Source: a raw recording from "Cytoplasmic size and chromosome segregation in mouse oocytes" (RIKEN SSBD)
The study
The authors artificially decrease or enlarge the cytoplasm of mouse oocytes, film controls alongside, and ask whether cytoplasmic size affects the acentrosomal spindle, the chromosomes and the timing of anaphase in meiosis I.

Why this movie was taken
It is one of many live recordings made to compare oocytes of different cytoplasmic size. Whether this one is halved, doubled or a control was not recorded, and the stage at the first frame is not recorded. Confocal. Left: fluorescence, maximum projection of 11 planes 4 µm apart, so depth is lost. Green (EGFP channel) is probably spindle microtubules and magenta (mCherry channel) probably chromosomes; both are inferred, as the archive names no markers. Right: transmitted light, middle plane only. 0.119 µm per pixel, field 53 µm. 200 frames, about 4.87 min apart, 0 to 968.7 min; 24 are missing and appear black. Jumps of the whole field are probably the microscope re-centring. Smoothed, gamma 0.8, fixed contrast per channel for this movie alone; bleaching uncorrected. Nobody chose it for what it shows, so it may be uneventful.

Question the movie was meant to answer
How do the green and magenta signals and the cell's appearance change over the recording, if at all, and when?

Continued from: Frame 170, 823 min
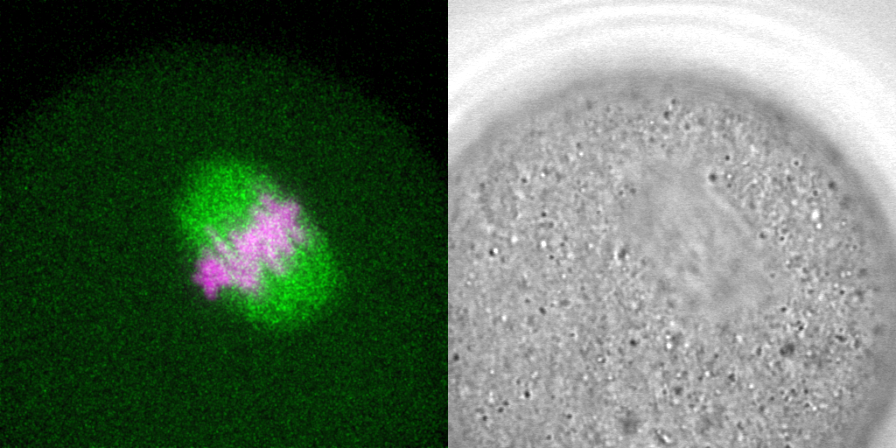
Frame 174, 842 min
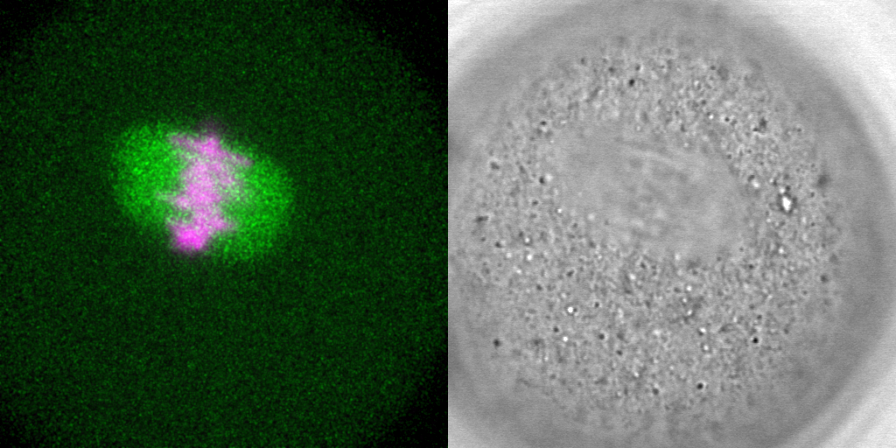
The oocyte still holds its homologs together, about 13.5 h after nucleolus loss. Many bivalents are rods along the spindle axis, and one slender body or overlapping pair, about 10 µm long, runs along one edge of the belt from 828 min, fitting opposed kinetochore tension. The central belt stays about 8–9 µm deep with no gap between two sets, so APC/C is probably still restrained. The bright rim body moves with the belt and remains at its far end, abutting it more closely by 842 min, perhaps only in projection.

The spindle stays about 23 µm long while turning 25–30° within 19 minutes. In projection it now lies only about 5 µm from the cell centre, and the cell margin is blurred because the middle plane has left the equator. Both fit an oocyte rolled so that its eccentric spindle sits above or below the centre, and the nearest visible cortex can no longer report migration.

With nearly the whole cell now in view, the diffuse reporter suggests roughly 60 µm across. Halving a 75 µm oocyte would give about 60 µm, which strengthens the halved reading without proving it.

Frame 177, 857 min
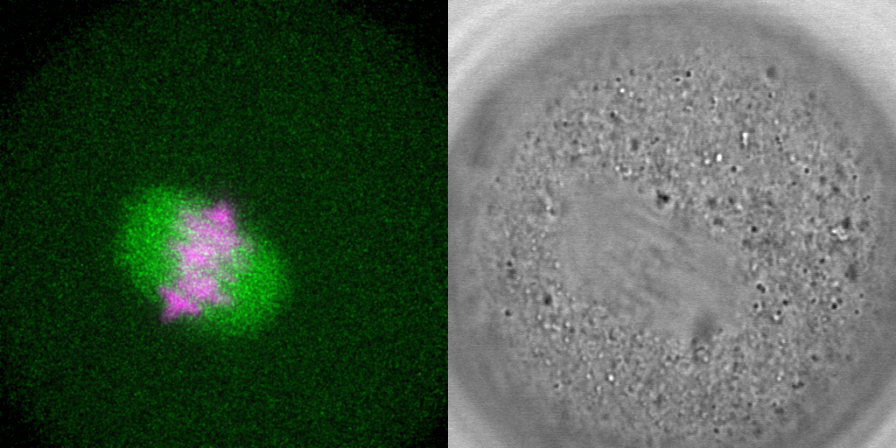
The oocyte keeps its homologs joined for another 15 minutes, now nearly 14 h after nucleolus loss, while its spindle rocks. The spindle axis turns a further 10–15° the same way by 847 min, then reverses by about 25° by 857 min, staying about 22–23 µm long with its bivalents turning along with it. Dark granule clusters appear beside the spindle from 852 min, as expected if out-of-plane rolling brings different cytoplasm into the middle plane. The reversal needn't be rolling alone; cytoplasmic flow or actin forces could also rock the spindle.

The slender body or overlapping pair at one belt edge spans about 10 µm along the axis through 852 min, consistent with a stretched bivalent, but by 857 min only a compact clump shows there. Across the belt, the rim body changes from a rounded mass to a forked one. Rotation could explain both. The belt stays about 8–9 µm deep without a central gap, so APC/C is probably still restrained.

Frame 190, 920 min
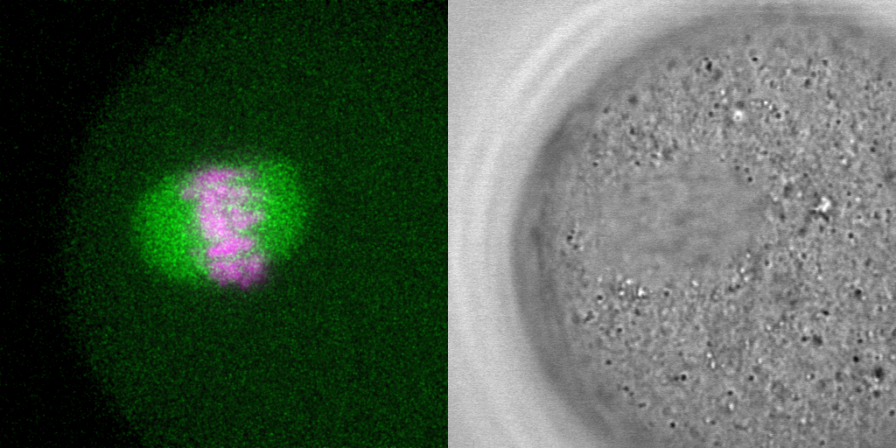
The oocyte still holds its homologs together, nearly 15 h after nucleolus loss. Slender chromosome bodies protrude from the belt toward one pole at 866 min, the other at 886 min and the first again at 910 min, but each is no longer distinct in the next view. They could be stretched bivalents shifting as attachments turn over, or rods brought into profile by rotation. By 920 min the belt is about 7–8 µm deep without a central gap, so APC/C is probably still restrained. The bright rim clump remains at one end of the belt.

The spindle axis turns little until 886 min, then swings about 50° by 920 min, projecting about 21 µm long. In projection the spindle also moves from near the cell centre to about 12 µm off it, approaching cortex on the side opposite to where it lay before it crossed the centre. Continued out-of-plane rolling of an eccentric spindle explains this without travel through the cytoplasm. One pole now points obliquely toward that cortex, roughly 7–8 µm away, instead of the axis lying parallel to it. Pole-first migration could begin this way, but the spindle centre is still about 17 µm from the cortex, so rolling remains sufficient.

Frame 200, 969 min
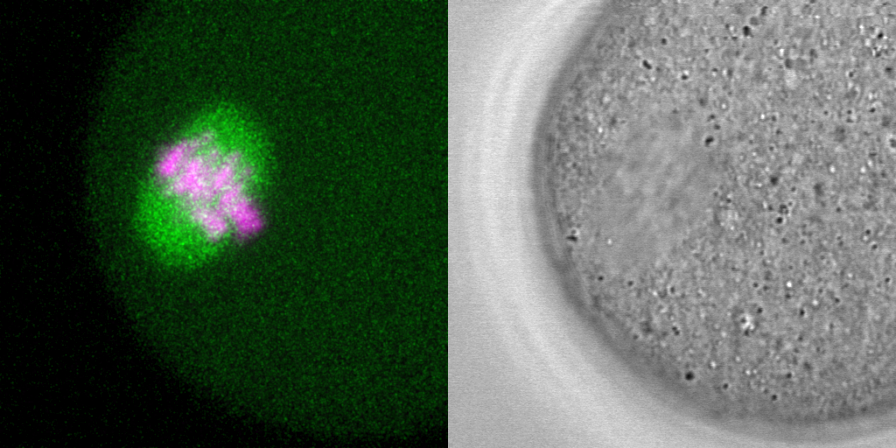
The oocyte ends the recording still in meiosis I, more than 15.5 h after nucleolus loss, with no homolog separation or polar body visible. At 944 min the bivalents open into an irregular ring around a microtubule-rich centre, about 10 µm across along the axis, while the spindle's projected length falls from about 21 to 18 µm. This gap isn't convincing anaphase: by 969 min the bivalents form an 8–9 µm belt again, many as rods along a spindle about 21 µm long, so a tilted view of the plate fits better.

The spindle turns about 40° between 944 and 969 min, carrying its rim body along, still partly outside the microtubules. One pole points obliquely at cortex about 6 µm away, and the centre is 13–14 µm off, farther than at its earlier closest, so pole-first migration isn't established.

APC/C probably remains restrained, whereas three sister recordings separated their homologs within about 6–9 h of nucleolus loss. In other work, smaller cytoplasm strengthens the mouse oocyte checkpoint and lengthens the time to APC/C activation, though one study found that attachment defects still did not prevent anaphase in reduced oocytes (reviewed in PMC10889803). A halved cell could therefore contribute. Light damage could too, since DNA damage alone holds mouse oocytes in meiosis I through the checkpoint (PMC5665484).

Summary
A mouse oocyte in meiosis I must build a spindle without centrosomes, place its bivalents under balanced tension, and hold homologs together until APC/C is activated. This oocyte starts at the edge of nuclear breakdown, with the microtubule reporter still partly kept out of the nucleus. Probable microtubules appear beside the chromatin by 5 min; between 24 and 29 min the nucleolus vanishes and the chromosomes compact, and the cortex over them briefly bulges. A microtubule ball moves inward, then elongates, becoming clearly bipolar by 151 min and about 27–28 µm long. Bivalents align as rods along its axis and gather into a belt by 219–258 min, as expected if homologs are pulled oppositely. The spindle then shrinks to about 22–25 µm and comes from about 20 to 10 µm beneath the cortex by 565 min, lying broadside, so partial migration is plausible. After that the system mostly holds. The spindle repeatedly turns between side-on and end-on, the belt looks tighter or looser largely with viewing angle, and about 20 bodies are counted at 506 and 642 min. No homolog separation or polar body is visible by 969 min, more than 15.5 h after nucleolus loss, whereas three sister recordings separated homologs after about 6–9 h. APC/C therefore probably stays restrained, though the cause is unknown.

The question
The movie answers this partly. The probable microtubule reporter changes from diffuse (0 min) to a small focus (5 min), a ball (83–107 min) and then a bipolar spindle (151 min onward). Its cytoplasmic background dims modestly between about 50 and 90 min, as the spindle fills, but shows no sustained fall afterwards, so recruitment fits better than bleaching. The chromosomes go from a shell around the nucleolus to compact bodies (29 min), then a belt. Dots at 380 min and belts at 526, 823 and 969 min show mostly changing orientation. In transmitted light the nucleolus disappears, a granule-free zone persists around the spindle, and no polar body forms. The movie cannot settle how cytoplasmic size matters: the 60–63 µm diameter, against roughly 65–73 µm in two sister oocytes, suggests halving, but size class is unrecorded for all of them.

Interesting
First, a chromosome body sits outside the microtubule mass at the spindle rim in many frames (380, 823, 969 min). One bivalent could be poorly attached and sustain checkpoint signalling; in mouse oocytes with reduced kinesin-5, outer bivalents fail to stretch and favour merotelic attachments (PMC12457643). I am fairly sure rim bodies recur, unsure it is always the same one. Tracking in full 3D with Mad2 and cold-stable microtubule staining would test this; Mps1 inhibition would show whether the checkpoint causes the hold.

Second, the spindle tumbles and swings. Most turns look like whole-cell rolling: in most side-on views up to about 625 min the axis stays within about 15° of parallel to the cortex, turning with it, and from 735 to 969 min the spindle crosses the projected cell centre and emerges on the other side. Around 686–701 min, however, the axis turned about 50° while its bearing in the cell turned less than 20°, suggesting flow or actin forces. My confidence is moderate. Cortical landmarks, actin reporters and formin-2 or Arp2/3 inhibition would separate these.

Third, the spindle shortens. Projected length peaks near 27–28 µm (136–219 min) but never exceeds about 25 µm after 258 min, even in the most side-on views, and width also falls slightly. Two sister spindles likewise shortened before dividing, from about 37 to 26 and 26 to 22 µm, so this is probably normal maturation rather than a sign of arrest; confidence is fairly good. Measuring pole-to-pole distance in 3D with pole markers would confirm it.

